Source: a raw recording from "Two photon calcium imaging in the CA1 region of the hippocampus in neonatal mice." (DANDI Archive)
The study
The authors image hippocampal area CA1 with a two-photon microscope in unanaesthetised, head-fixed mouse pups 5 to 12 days old. They ask how the activity of pyramidal cells and inhibitory interneurons relates to the pup's own movements, and whether this changes with age.

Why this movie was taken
It is one of many recordings of spontaneous activity, not chosen for what it shows, and may be uneventful. Wild-type (SWISS) pup 190226_190308, postnatal day 10, pyramidal cell layer. One grey panel shows GCaMP6s, virally expressed (ventricular injection at birth) in both pyramidal cells and interneurons; brightening reports a calcium rise. No marker separates the two cell types. The clip runs 0 to 59.7 s in 169 frames, about 0.35 s apart, each averaging 3 raw frames, so faster changes are blurred. A displayed pixel is nominally 1 µm (enlarged 2x). Contrast is fixed, gamma 0.8, with slight smoothing. The authors corrected motion and edges are trimmed, but body movements can still shift the focal plane. The view may be rotated or mirrored. No stimulus is recorded. Mean running speed (unit not given) is above zero in the 3 s bins from 3 to 15 s (0.1, 0.3, 0.4, 0.1) and 0.0 in all others.

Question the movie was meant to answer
When and where does CA1 fluorescence change, if at all, and does it bear any relation to the pup's movement?

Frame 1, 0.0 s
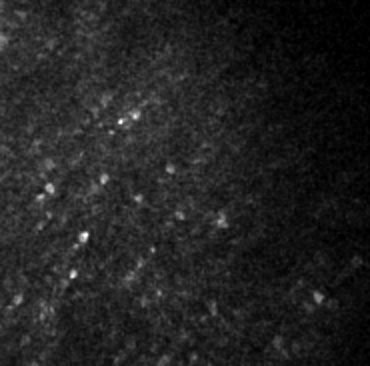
CA1's pyramidal layer is a sheet of packed excitatory cell bodies, contacted by interneurons whose GABAergic axons control when they fire. When a neuron fires, calcium enters through voltage-gated channels and binds GCaMP6s, which brightens within a few hundred milliseconds and decays over a second or more, so bursts outlast the spikes that cause them. In young pups, other work shows that twitches and other movements send sensory feedback to the hippocampus and recruit synchronous CA1 activity. Around the start of the second postnatal week, perisomatic inhibition strengthens and this response gives way to reduced firing after movement. At postnatal day 10 this pup should be near or just past that switch, so the test is whether its brief locomotion from 3 to 15 s is accompanied by recruitment, suppression or neither.

The pup is not running in this opening bin, and the network shows no population-wide calcium event: a dozen or so scattered compact cell bodies, about 10 µm across, stand out from dim neighbours and neuropil. One frame cannot say whether these cells have just fired or simply have high resting fluorescence or strong expression, nor which are interneurons. Signal fades toward one side of the field, probably from uneven depth, illumination or expression, so silence there would be weak evidence of inactivity.

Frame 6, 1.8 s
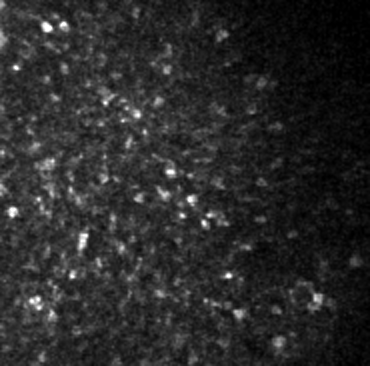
CA1 appears to recruit a dispersed set of neurons while the wheel is still, although part of the change is probably a shift of the imaged plane. Several dozen cell bodies now stand out instead of about a dozen. They join in steps: some sharpen by 0.4 s, and more appear at about 1.1 s, including a neighbouring pair that stays bright to 1.8 s. Persistence over several frames fits GCaMP6s reporting calcium from firing, and the scatter suggests shared input rather than spread from one focus. A few initially bright cells dim meanwhile, so this is not a uniform gain change.

However, fine neuropil texture changes too, and a ring about 40 µm wide, too large for a soma, emerges late, as expected if tissue moved. The opening frame was streaked, probably by motion, so its apparent quiet was weak evidence. A twitch could produce both displacement and sensory recruitment without turning the wheel, but none is recorded here.

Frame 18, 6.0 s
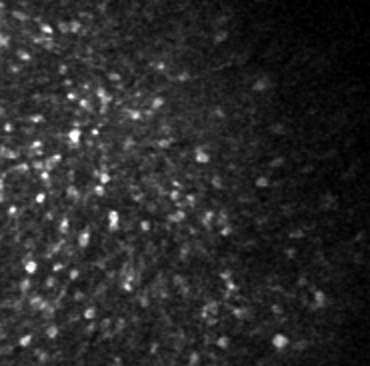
CA1 continues to fire sparsely as the pup starts to run, with different cells taking turns rather than the whole layer switching on. One soma lights up around 2.5 s and has lost most of its signal by 4.3 to 4.6 s. Another rises between 3.2 and 3.6 s, peaks near 4.3 s and is down by about 40% at 6.0 s. These fast rises and slower decays fit GCaMP6s transients after bursts. An elongated cell dims after about 2 s, while its neighbour about 35 µm away, faint until then, strengthens from 5.7 s. Such independent timing argues for real firing, probably from differing synaptic drive and local inhibition.

The tissue itself moves inside this first running bin: at 4.6 s the fine texture changes abruptly across the field, the sharpest such break in the interval, with a smaller one near 6.0 s. The rise in strongly bright somata by 6.0 s (from about 14 to about 22) could therefore be early movement-related recruitment, a new imaging plane, or both. Turnover began before the 3 s bin, and that bin cannot place running onset exactly. No clear suppression is visible so far.

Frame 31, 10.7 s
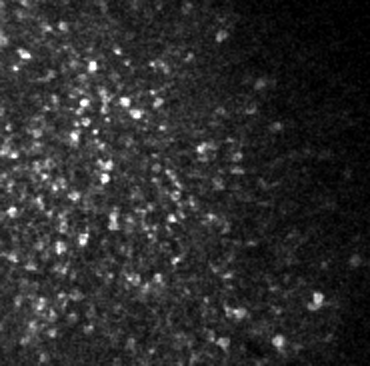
CA1 keeps trading one small set of active cells for another as the pup runs, including in its fastest bin (9 to 12 s), with neither a layer-wide calcium surge nor a clear pause. On the better-labelled side, one soma bright at 6.0 s fades over the next two seconds or so. Another flares by 6.8 s and declines slowly through 10.7 s. Later, one soma brightens by 8.5 to 9.2 s, having faded after 6.0 s, and its neighbour about 20 µm away follows only at 9.9 s; both stay bright at 10.7 s. Fast rises, slow decays and staggered onsets suggest separate bursts, probably driven by differing inputs and limited by local inhibition.

If running recruits cells here, it does so sparsely, and turnover like this was already present before it. The fine speckle and altered outlines at 10.7 s probably reflect movement and image noise, so cells seen only then are not secure evidence of firing.

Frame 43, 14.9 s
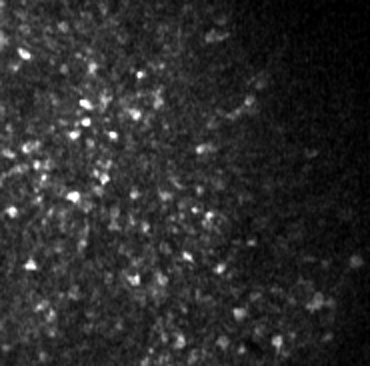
CA1 keeps firing in small, staggered groups as the pup slows (mean speed falls from 0.4 in the 9 to 12 s bin to 0.1), still without a layer-wide surge. Two somata about 15 µm apart brighten together by 11.4 s and are strongest near 12.1 s. Another rises between 10.7 and 12.1 s, then fades over the next two to three seconds, a GCaMP6s-like burst and decay that its bright neighbour does not share. Two more somata, about 80 µm apart, become bright together between 12.8 and 13.5 s and remain so, so some cells probably receive common input, although two coincidences could be chance.

Firing does not fall as the pup slows. About 90 to 95 somata still stand out from 12.8 to 14.9 s, slightly more than the 80 or so just before running, and two cells switch on between 13.9 and 14.6 s. The tissue is at its steadiest here, so these onsets are more secure than earlier ones. A process on the dim side nevertheless emerges gradually from 12.1 s, so slow focal drift continues, though dendritic calcium could contribute. Cells first bright at 14.9 s need later frames to confirm firing.

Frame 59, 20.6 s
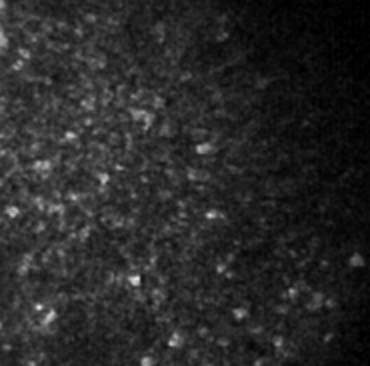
CA1 activity thins out in the five seconds after the last running bin, the first decline here that could be post-movement suppression. About 90 somata stand out at 14.9 s and about 50 at 20.6 s, and the strongly bright ones fall from about 20 to one or a few. In the active cluster on the better-labelled side, one soma dims by 17.8 s, another by 18.8 s and a third only after that. These staggered declines fit GCaMP6s signals decaying as bursts end, probably through waning excitation, stronger perisomatic inhibition, or both. The diffuse signal between the somata stays constant to within about 3%, so the loss is confined to compact cells rather than a general dimming.

Firing does not stop outright. A soma toward the dim side brightens from 16.0 s, peaks near 17 s and fades by 20.6 s, and one at the better-labelled edge dims by 17.4 s, then recovers to a peak near 19.2 s. Slow focal drift remains a serious alternative: there is no sudden displacement, but the fine texture moves steadily away from that seen during running, the process on the dim side disappears by 18.8 s, and one dim-side soma gradually strengthens. Whether the lost cells return in place will help separate quiet cells from displaced ones.

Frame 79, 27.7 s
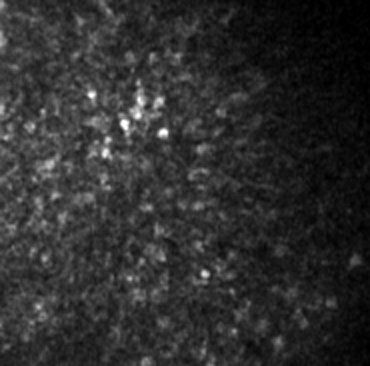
CA1 stays subdued until about 24 s, then a local group fires together more than ten seconds after the last running bin. One close pair of somata flashes at 21.3 to 21.7 s and is gone by 23.1 s; one of its positions lights up again at 25.2 s, as expected of a cell that stayed in place and fired twice. From 24.2 s a patch on the better-labelled side strengthens. Its members then switch on one after another, with clear onsets near 26, 27 and 27.5 s, and by 27.7 s about eight somata within roughly 100 µm are bright, the clearest recruitment so far.

This staggered build-up suggests shared local drive, perhaps from common inputs or recurrent excitation. The diffuse signal also rises, by about 15% across the field at 27.7 s, so many neurites beyond the group probably share weaker activity. The still wheel shows that locomotion is not required. The fine texture shifts briefly at 24.5 s, so an unrecorded twitch could have moved the tissue and contributed input. Recovery would fit waning post-movement suppression, but mostly different cells return. A changed plane may exaggerate the contrast; later decay of the group in place would confirm firing.

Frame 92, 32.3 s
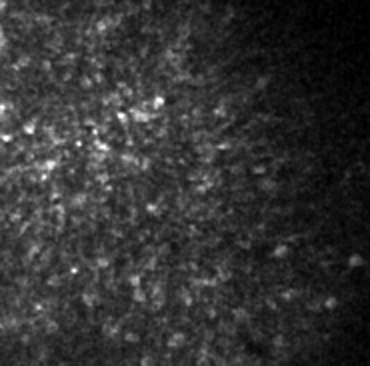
CA1's local burst fades as its cells stop firing, and from about 30 s the whole layer begins to brighten with the wheel still. Several members of the 27.7 s group decay in place, losing about half their signal in one to two seconds and most of it by about 30.5 s, while one close neighbour recovers and stays bright. This selective decay supports the earlier reading of real firing, and fits GCaMP6s releasing calcium as pumps clear it.

The diffuse signal, back at its resting level at 29 to 30 s, then climbs to about 29% above it by 32.3 s. The rise reaches its midpoint within about a second in all parts of the field and is not accompanied by any sudden change in texture, so it is more likely a population-wide increase in calcium in dendrites and axons, with out-of-focus cells adding to it, than a brief displacement. In other work dendritic calcium accompanies synaptic input and axonal calcium accompanies spiking (PMC6664352). On top of it individual somata switch on: one about 150 µm from the earlier group by 30.9 s, another at the same moment, and a third by 31.3 s. Common input from entorhinal cortex or CA3 is a plausible source. Locomotion is not needed; an unrecorded twitch remains possible, and slow focal drift could contribute to the diffuse change.

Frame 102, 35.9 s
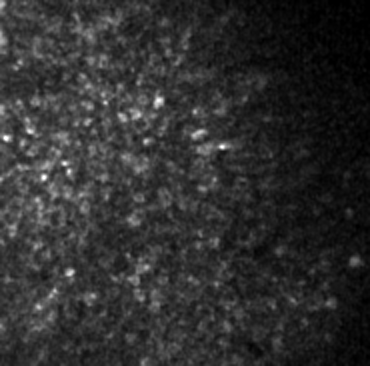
CA1 reaches the peak of a layer-wide brightening at about 33.4 s, with the wheel still, and then slowly subsides. The diffuse signal stands about 37% above its resting level at the peak and is still 17% above it at 35.9 s. Such a slow, field-wide swell suggests that many neurites and out-of-focus neurons share a raised calcium level, probably from synchronous input to the layer, although few in-focus somata become very bright. The fine texture remains steady from frame to frame, so no abrupt displacement explains it, but a slow change of plane cannot be excluded.

Individual cells keep their own timing within this event. Two somata bright at 32.3 s fade steadily through about 34 s. One switches on between 33.4 and 33.8 s and has lost more than half its signal by 35.2 s, and another rises at 34.1 to 34.5 s and fades over the next second or so. A soma remote from the main cluster appears suddenly at 34.8 s and begins to dim by 35.9 s. These brief rises and decays in place fit separate bursts. A core soma on the better-labelled side stays bright throughout, through sustained firing or high resting fluorescence. At 35.9 s two cells about 25 to 30 µm apart are bright; whether they decay in place will show if they fired.

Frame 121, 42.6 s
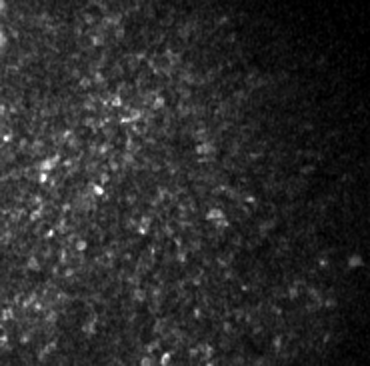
CA1's layer-wide brightening dies away by about 38 s, and a weaker one follows near 40 s, with the wheel still. The diffuse signal returns almost to its resting level at 38.4 s, swells again by about 14% at 39.8 s and subsides to a few per cent above rest by 42.6 s, so the population probably receives another, smaller shared drive.

Activity in single cells passes between small local groups. Three somata within about 30 µm of each other, bright at 35.9 s, fade by 38.0 s. One lights up again in the same place by 39.1 s, remains visible and strengthens from 41.6 s, as expected if a stationary cell fires repeatedly. About 60 to 70 µm away another soma flares by 39.1 s and decays over the next two to three seconds, and a more distant one toward the middle of the field flares at 39.4 s and decays just as slowly; both are typical GCaMP6s transients, and they coincide with the second swell. A neighbour only about 15 µm from the first of these brightens at 41.6 s and stays bright. Neighbours thus fire at different times, probably through differing synaptic drive and local inhibition.

Several cells appear only at 42.6 s and need later frames to confirm firing. An unrecorded twitch remains possible.

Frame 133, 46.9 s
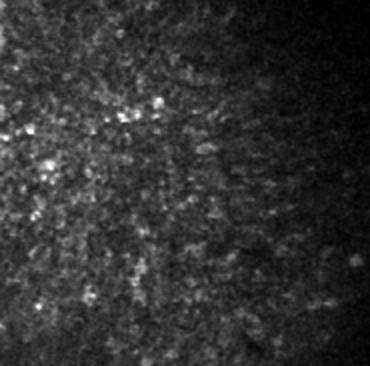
CA1 fires a small, dispersed synchronous burst at 43.0 to 43.4 s with the wheel still, and from about 46 s the whole layer starts to brighten. In the burst at least four somata, the farthest pair roughly 160 µm apart, brighten within two frames. They dim in place over the next one to three seconds, and by 46.9 s are gone or barely visible. The shared onset and slow GCaMP6s-like decay suggest common input, perhaps from entorhinal cortex or CA3; the diffuse signal barely changes at that moment, so recruitment is sparse. Two of these cells were already visible at 42.6 s, so not all the late brightening there was displacement.

Activity then shifts locally. In the upper cluster, one soma strengthens at 44.1 s and stays bright, while its partner about 15 µm away fades, so close neighbours again differ in drive or inhibition.

From 45.8 s the diffuse signal climbs, reaching about 25% above rest by 46.9 s, while several somata on the better-labelled side brighten from 46.2 s. That is the onset of a second large population event, probably raised calcium in dendrites, axons and out-of-focus cells across the layer. An elongated structure breaks into separate spots meanwhile, so some tissue movement, possibly an unrecorded twitch, may accompany it.

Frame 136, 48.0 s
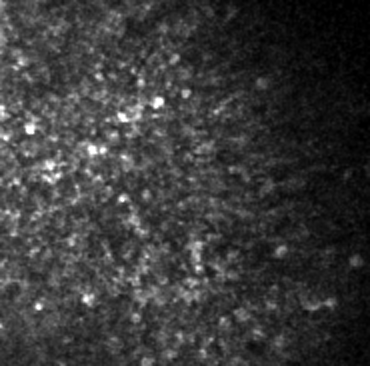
CA1 is swept by the strongest layer-wide brightening so far, with the wheel still. The diffuse signal, 25% above rest at 46.9 s, is 50% above it at 48.0 s. It rises in all parts of the field within about a second, by about 20 to 65% depending on place, while a well-isolated soma on the dim side hardly changes, so a simple change in illumination or detector gain is unlikely. The probable cause is a synchronous increase in calcium throughout the dendrites, axons and out-of-focus cells of the layer, as in a network burst. Other work finds that such bursting in CA1 peaks in the second postnatal week, after inhibition has become effective (PMC9762703).

In-focus somata join in sequence. Near the middle of the better-labelled side, one begins to brighten at 47.3 s and is strong by 47.6 s. A neighbour about 12 µm away appears at 47.6 s, another soma about 60 µm away follows over the same steps, and a further one near the middle of the field rises from 47.6 s. Shared input reaching threshold at slightly different times would give this order.

The elongated structure fades as another emerges about 70 µm away and the dim-side process sharpens, so some change of imaging plane is possible. It could add apparent somata, but no abrupt break in texture marks this surge.

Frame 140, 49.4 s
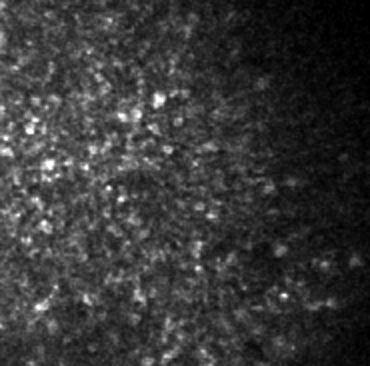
CA1's layer-wide event peaks at about 48.3 s, when the diffuse signal is roughly 55% above rest, and begins to fade, with the wheel still. At 49.4 s it is still about 40% above rest, and around a hundred somata stand out, so the population remains more active than in the preceding seconds. A rise lasting about two and a half seconds, followed by a gradual decline, is slower than a single GCaMP6s transient and suggests many overlapping bursts rather than one volley.

Within it, cells start and stop separately. The two neighbours about 12 µm apart dim: the weaker has lost most of its signal by 48.7 s, and the stronger has fallen by about a third by 49.4 s. The soma about 60 µm away stays bright, so it probably fired longer. A cell about 20 µm from that one switches on at 48.3 s and persists through 49.4 s, again consistent with staggered recruitment. Nearby cells hold their positions, so these changes are better explained by calcium than by movement.

In the upper cluster, a diffuse patch beside the steady soma resolves into a compact cell by 49.0 s, so small tissue displacement may contribute. Cells first bright at 49.4 s, including one toward the dim side, remain unconfirmed.

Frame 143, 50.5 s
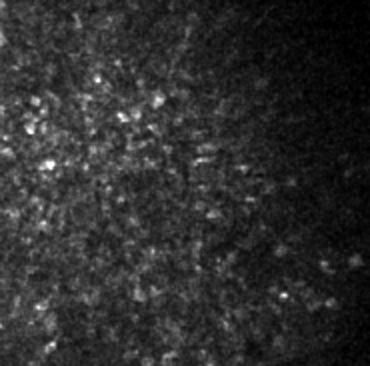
CA1's layer-wide event is ending: the diffuse signal falls from about 41% above rest at 49.4 s to about 14% at 50.5 s, across the field, and the number of somata that stand out falls from about 105 to about 80. This is the decline expected as a population burst stops and GCaMP6s signals decay, probably because excitation runs down and inhibition restrains further firing, though neither is measured. Frame-to-frame texture is steadier than usual here, which makes sudden tissue movement an unlikely cause.

Single cells still differ. Two somata about 20 µm apart on the better-labelled side, bright at 49.4 s, dim in place over the next second. Meanwhile a soma about 35 µm from a steady bright cell strengthens at 49.8 s, peaks near 50.1 s and is already weaker by 50.5 s, and another, some distance from it, becomes bright at 50.1 s and stays so. These opposite changes in cells that keep their positions suggest separately timed bursts, probably set by each cell's own inputs and inhibition. The cell toward the dim side, unconfirmed at 49.4 s, persists in place, which makes firing more likely.

Thin processes that emerge as the background falls may simply be unmasked. The wheel is still; an unrecorded twitch before the event cannot be excluded.

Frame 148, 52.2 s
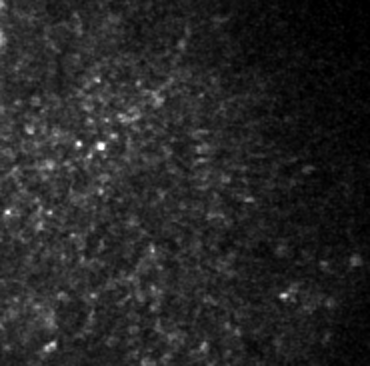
CA1 falls quiet after its layer-wide event while a compact group on the better-labelled side fires, with the wheel still. The diffuse signal is back at its resting level by 51.5 s and about 9% below it at 52.2 s, and the somata that stand out drop from about 80 to about 45. Exhausted drive or inhibition following the burst could produce such a dip, but a slow change of plane could too, because several somata lose their compact outlines as thin processes sharpen.

Against this decline, one soma, not distinct at 50.8 s, appears at 51.2 s, strengthens by 51.5 s and stays bright at 52.2 s, the fast rise and persistence expected of GCaMP6s during a burst. A cell about 21 µm away follows, faint at 51.9 s and bright at 52.2 s, and another, roughly 115 µm away, brightens from 51.5 s. Staggered onsets suggest separate bursts, perhaps helped by shared input; decay in place would strengthen that reading. A soma about 70 µm from the first dims gradually from 50.5 s, which fits calcium clearance after firing stops. The cell toward the dim side persists.

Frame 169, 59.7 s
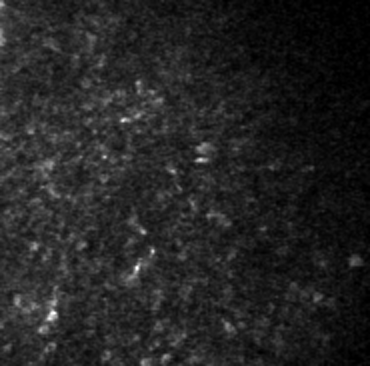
CA1 ends the clip quiet after its layer-wide events, with a few cells active in turn and the wheel still. The diffuse signal reaches its lowest point, about 18% below rest, at 53.3 s, partly recovers by 54.4 s, and swells slightly at 58.3 s. The compact pair from 52.2 s (about 21 µm apart) dims in place and is almost gone by 55 s. Its weaker member lights up again at 56.1 to 56.5 s and its stronger member by 57.2 s; both then fade over about two seconds, probably second bursts fired at different times by neighbouring cells. A soma in the upper cluster is bright from 54 to 58.6 s, then weakens, and a bright cell toward the dim side fades between 52.2 and 54.7 s.

The imaged plane changes abruptly between 53.3 and 54.4 s, so part of the dip and of the cell turnover there is probably displacement rather than silence. By 59.7 s thin processes emerge and somata recede; those processes need not be active dendrites.

Overall, sparse firing occurs with and without running, and the strong layer-wide events came only while the wheel was still. The thinning of bright somata after running fits emerging inhibition, but one bout, drift and unrecorded twitches leave that unproven.

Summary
CA1 pyramidal cells and interneurons share excitatory input, and local inhibition limits which cells fire. GCaMP6s brightens as firing admits calcium, then fades over about a second or more. This minute shows two kinds of activity: sparse bursts in scattered somata throughout, and slow layer-wide brightenings only while the wheel is still.

About 80 somata already stood out by 1.8 s, before the first running bin. During running (3 to 15 s) cells brightened and faded at staggered times, the number standing out rose slightly to about 95, and the diffuse signal between them hardly changed. Bright somata then became fewer, to about 50 by 21 to 24 s, while the diffuse signal stayed constant. A local group of about eight cells built up by 27.7 s with a field-wide rise of about 15%.

Two large layer-wide events followed. The diffuse signal climbed from 30 s to about 37% above rest at 33.4 s, and from 46 s to about 55% above rest at 48.3 s. A weaker swell came near 40 s. Each large event rose over two to three seconds almost together across the field and then decayed, the last to about 18% below rest at 53.3 s. A sparse synchronous burst at 43.0 to 43.4 s came between them.

The imaged plane shifted abruptly at 4.6, 24.5 and 53.3 to 54.4 s, with smaller breaks near 6.0 and 8.5 s, and drifted slowly after running, so part of the turnover in visible cells is displacement.

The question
The movie answers partly. Fluorescence changes throughout. Before 25 s the changes are in scattered somata; later the strongest changes involve the whole layer. Brightening and decay in place are the best evidence of firing by single cells, as at 43.0 to 45.5 s and 51.2 to 55 s.

Running is accompanied by at most a slight increase in bright somata, with no layer-wide event, and some of that increase coincides with plane shifts. The layer-wide events begin 15 s or more after the last running bin, so locomotion is not required for them. The fall in bright somata after 15 s could be post-movement suppression, but it is a single bout with 3 s bins, slow drift and no record of twitches. It neither establishes nor excludes recruitment or suppression.

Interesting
1. Layer-wide brightenings occur with the wheel still. They could be network bursts, which in other work peak in CA1 in the second postnatal week (PMC9762703), driven either internally or by twitches through sensory feedback. A second clip of this pup shows similar surges at zero running speed. In a 7-day-old pup from the same study, large surges peak soon after several scored twitches; another 10-day-old stays nearly flat despite scored movement. Confidence is high that the brightening is field-wide, moderate that it is calcium, since no abrupt shift accompanies it but slow focus change remains possible, and low for cause. Test with limb video, nuchal EMG and hippocampal field recording, using a calcium-independent fluorophore to track the plane.

2. Neighbouring somata fire at different times, while at least four cells up to about 160 µm apart brightened together near 43 s. This could reflect dispersed assemblies sharing input. Confidence is moderate for independent timing and low for assemblies. Test by comparing repeated coactivation with time-shuffled traces in longer, plane-stabilised recordings.

3. One soma on the dim side is nearly lost at 6 to 9 s, strengthens gradually until about 20 s and then stays visible without following the layer-wide surges. It could be a cell with high resting fluorescence that moves in and out of focus, or a tonically firing interneuron. Confidence is moderate that it tracks the imaging plane, low for identity. Test with an interneuron marker and a short focal stack.

